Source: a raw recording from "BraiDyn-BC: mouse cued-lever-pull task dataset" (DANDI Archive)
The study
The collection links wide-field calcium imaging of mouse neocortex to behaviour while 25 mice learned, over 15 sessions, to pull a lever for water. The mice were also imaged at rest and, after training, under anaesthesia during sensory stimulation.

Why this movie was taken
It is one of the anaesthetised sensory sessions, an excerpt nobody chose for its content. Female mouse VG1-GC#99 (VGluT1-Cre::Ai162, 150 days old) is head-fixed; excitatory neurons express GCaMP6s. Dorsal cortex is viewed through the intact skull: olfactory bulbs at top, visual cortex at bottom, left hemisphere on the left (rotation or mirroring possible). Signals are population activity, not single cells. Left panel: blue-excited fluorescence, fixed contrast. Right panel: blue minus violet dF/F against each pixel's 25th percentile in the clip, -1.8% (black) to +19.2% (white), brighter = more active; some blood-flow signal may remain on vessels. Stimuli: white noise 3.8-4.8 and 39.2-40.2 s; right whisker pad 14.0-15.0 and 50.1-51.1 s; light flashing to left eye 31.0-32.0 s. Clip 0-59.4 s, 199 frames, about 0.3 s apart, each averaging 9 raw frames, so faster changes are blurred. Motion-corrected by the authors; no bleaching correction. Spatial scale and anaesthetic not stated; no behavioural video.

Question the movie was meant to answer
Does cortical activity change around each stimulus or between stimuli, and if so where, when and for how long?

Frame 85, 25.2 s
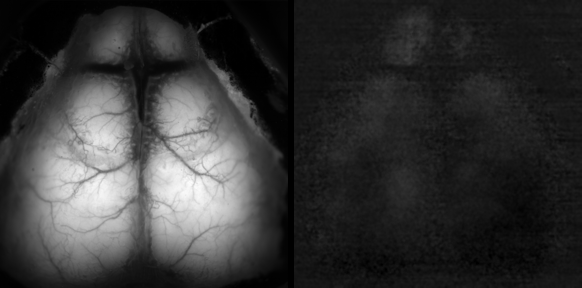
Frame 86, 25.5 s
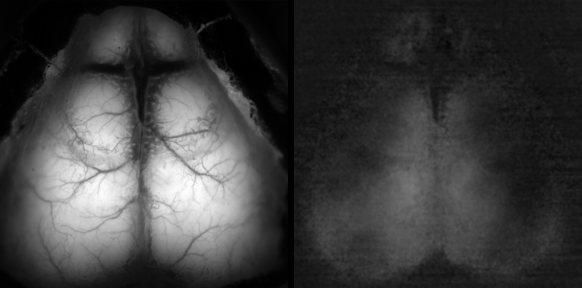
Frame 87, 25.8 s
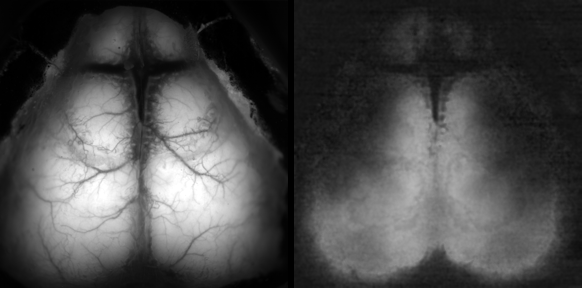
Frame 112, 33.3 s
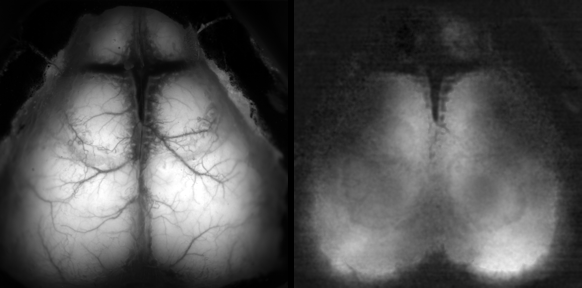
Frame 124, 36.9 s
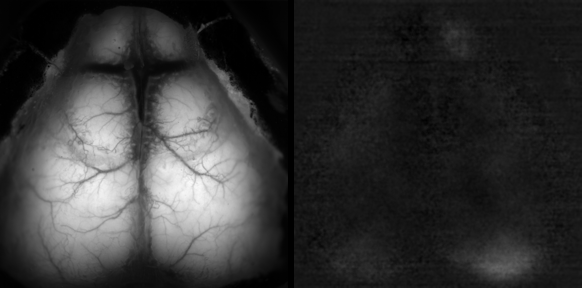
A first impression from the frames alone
Parietal tissue that stays active longest in one burst becomes a hole in the next. Frames show right parietal cortex as the brightest late residue of the sixth burst (27.0 s) and still glowing at 28.8 s. During the flash burst, nearly the same place is a sharply dark oval (32.1 s) that is still dim at 33.3 s while its surroundings are bright. Adaptation and synaptic depression are known to reduce excitability after up states. Inference: a local, use-dependent memory of about three to five seconds decides which tissue joins the next burst. This is more specific than a whole-cortex recovery time, which the notes found a poor predictor.

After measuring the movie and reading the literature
One parietal burst hole, no general local memory
In an anaesthetised mouse, a patch of parietal cortex that was bright after one wave of activity joined the next wave weakly, but over 52 pairs of successive waves in three mice, a patch's earlier activity did not predict how weakly it joined the next one.

The general claim came out against the test: only 21 of 52 consecutive burst pairs in three anaesthetised mice show a negative relation between where activity lingered and where the next burst was weak. Two needed tests could not be run: the full 15-minute sessions, and repeated flashes after a parietal flare.

What is seen is one event in one movie. At 28.8-29.4 s a right parietal spot, with a weaker left partner, stands about 2 dF/F points above its surroundings. At 32.1-33.3 s a deficit of up to 2.9 points lies 3-14 pixels away. The bright spot is not just tissue that stayed on longest. Its signal had decayed, then rose again at 28.8 s in both hemispheres, so it was a small separate flare. At 27.0 s the brightest point was about 20 pixels from the later hole. The hole itself is a weak response, not silence.

The same disc was clearly low in 4 of the 8 bursts with a predecessor, and only 1 of those 4 followed a positive local residue. Across the cortex, with calcium decay removed, mean correlations are 0.032, -0.026 and 0.121. An implanted 10% depression is detected in all three movies, a 5% one in two, so a weaker effect remains possible. The blob test also found nothing, without its own control.

Evidence against my reading: the chosen pair is unusual, with none of 56 non-consecutive pairings as negative. But it was selected for looking striking, and the last pair is as strongly positive (+0.78). In mouse 48 all four pairs at least 3 s apart are negative for late fluorescence, but only two of four for late input.

Could processing have made it? Motion and violet subtraction did not. The fixed per-pixel baseline cannot turn a patch bright and then dark (inference). Averaging nine frames blurs onset order, and the one-minute excerpt limits this movie to eight pairs. Peak-minus-trough scoring without decay removal does create a false negative relation in one mouse (-0.37).

My best explanation is that bursts recruit varying combinations of areas. In this mouse parietal cortex was not low in 2 of 2 sound bursts and low in 2 of 2 whisker and 1 of 1 flash bursts, but the other mice do not share this split. The cause is therefore untested.

The nearest paper opened, PMC9722264, reports a refractory period near 2 s after spontaneous slow waves. A local, longer version would be new, but it rests on one pair. The passages read in the source paper do not discuss single bursts.

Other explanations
1. Local use-dependent depression as the general rule for burst recruitment: about 5%. 21 of 52 pairs negative, against a working positive control.
2. The same depression in this pair only, after a focal flare: about 15%. For: co-location, right stronger than left in both, 0 of 56 non-consecutive pairings as negative. Against: n = 1, selected; similar deficits arise without prior activity in bursts 4, 5 and 9; the match at 27.0 s is poor.
3. A weak effect below detection (under roughly 5-10% gain per s.d.), or one limited to intervals of 3 s or more: about 10%. Only 21 pairs have such intervals (7, 4, 10), of which 13 are negative for late fluorescence (4, 4, 5) and 10 for late input (3, 2, 5). Underpowered.
4. Flash-driven suppression of parietal cortex: about 5%. One flash in this clip; locally low in 1 clear case of 4 flashes in the other mice.
5. Processing artefact: rejected as the cause of the visible hole. But response measured as peak minus trough, without decay removal, gives a false negative relation in mouse 48 (r -0.37).

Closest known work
Nearest: PMC9722264 (opened, passages). Sensory-evoked slow waves depend on a refractory period of about 2 s after spontaneous waves. Same: anaesthetised or sedated mice, evoked waves shaped by earlier waves. Differs: time since the last wave, not pixelwise local activity, in the passages read. Left as new: only a possible local, longer version, resting here on one pair; not established.
PMC5401891 (opened, passages): voltage imaging; global waves form a conserved repertoire of motifs. Same: wave patterns vary. Differs: barbiturate, no residue test in passages read.
PMC7835516 (opened, passages): isoflurane bursts in rats, shifting local foci and homotopic correlation. Same: spatially variable, bilateral bursts. Differs: no prediction from prior local residue in passages read.
PMC3504086 (opened, passages): sensory-evoked bursts under isoflurane; no local history effect in passages returned.
PMC8790481 (abstract only): whole-brain model with slow oscillations induced by local adaptation; theoretical relative of the reader's idea.

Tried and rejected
Peak-minus-trough maps: biased by calcium carry-over. Raw-peak maps: biased the other way, +0.28 and +0.25 in the other mice. First window used reached back over the previous burst's peak, so it was not late-only; repeated with a late-only window, same conclusion. Results that went against my reading: previous-peak to next-peak maps negative in this movie (-0.34, p 0.033), but +0.12 and +0.09 elsewhere; one nominal p of 0.045 in mouse 48 out of 12 tests; all 4 long-gap late-fluorescence pairs in mouse 48 negative. Correlation strength does not follow burst interval in any movie (p 0.17 to 0.95). Motion and violet subtraction rejected.

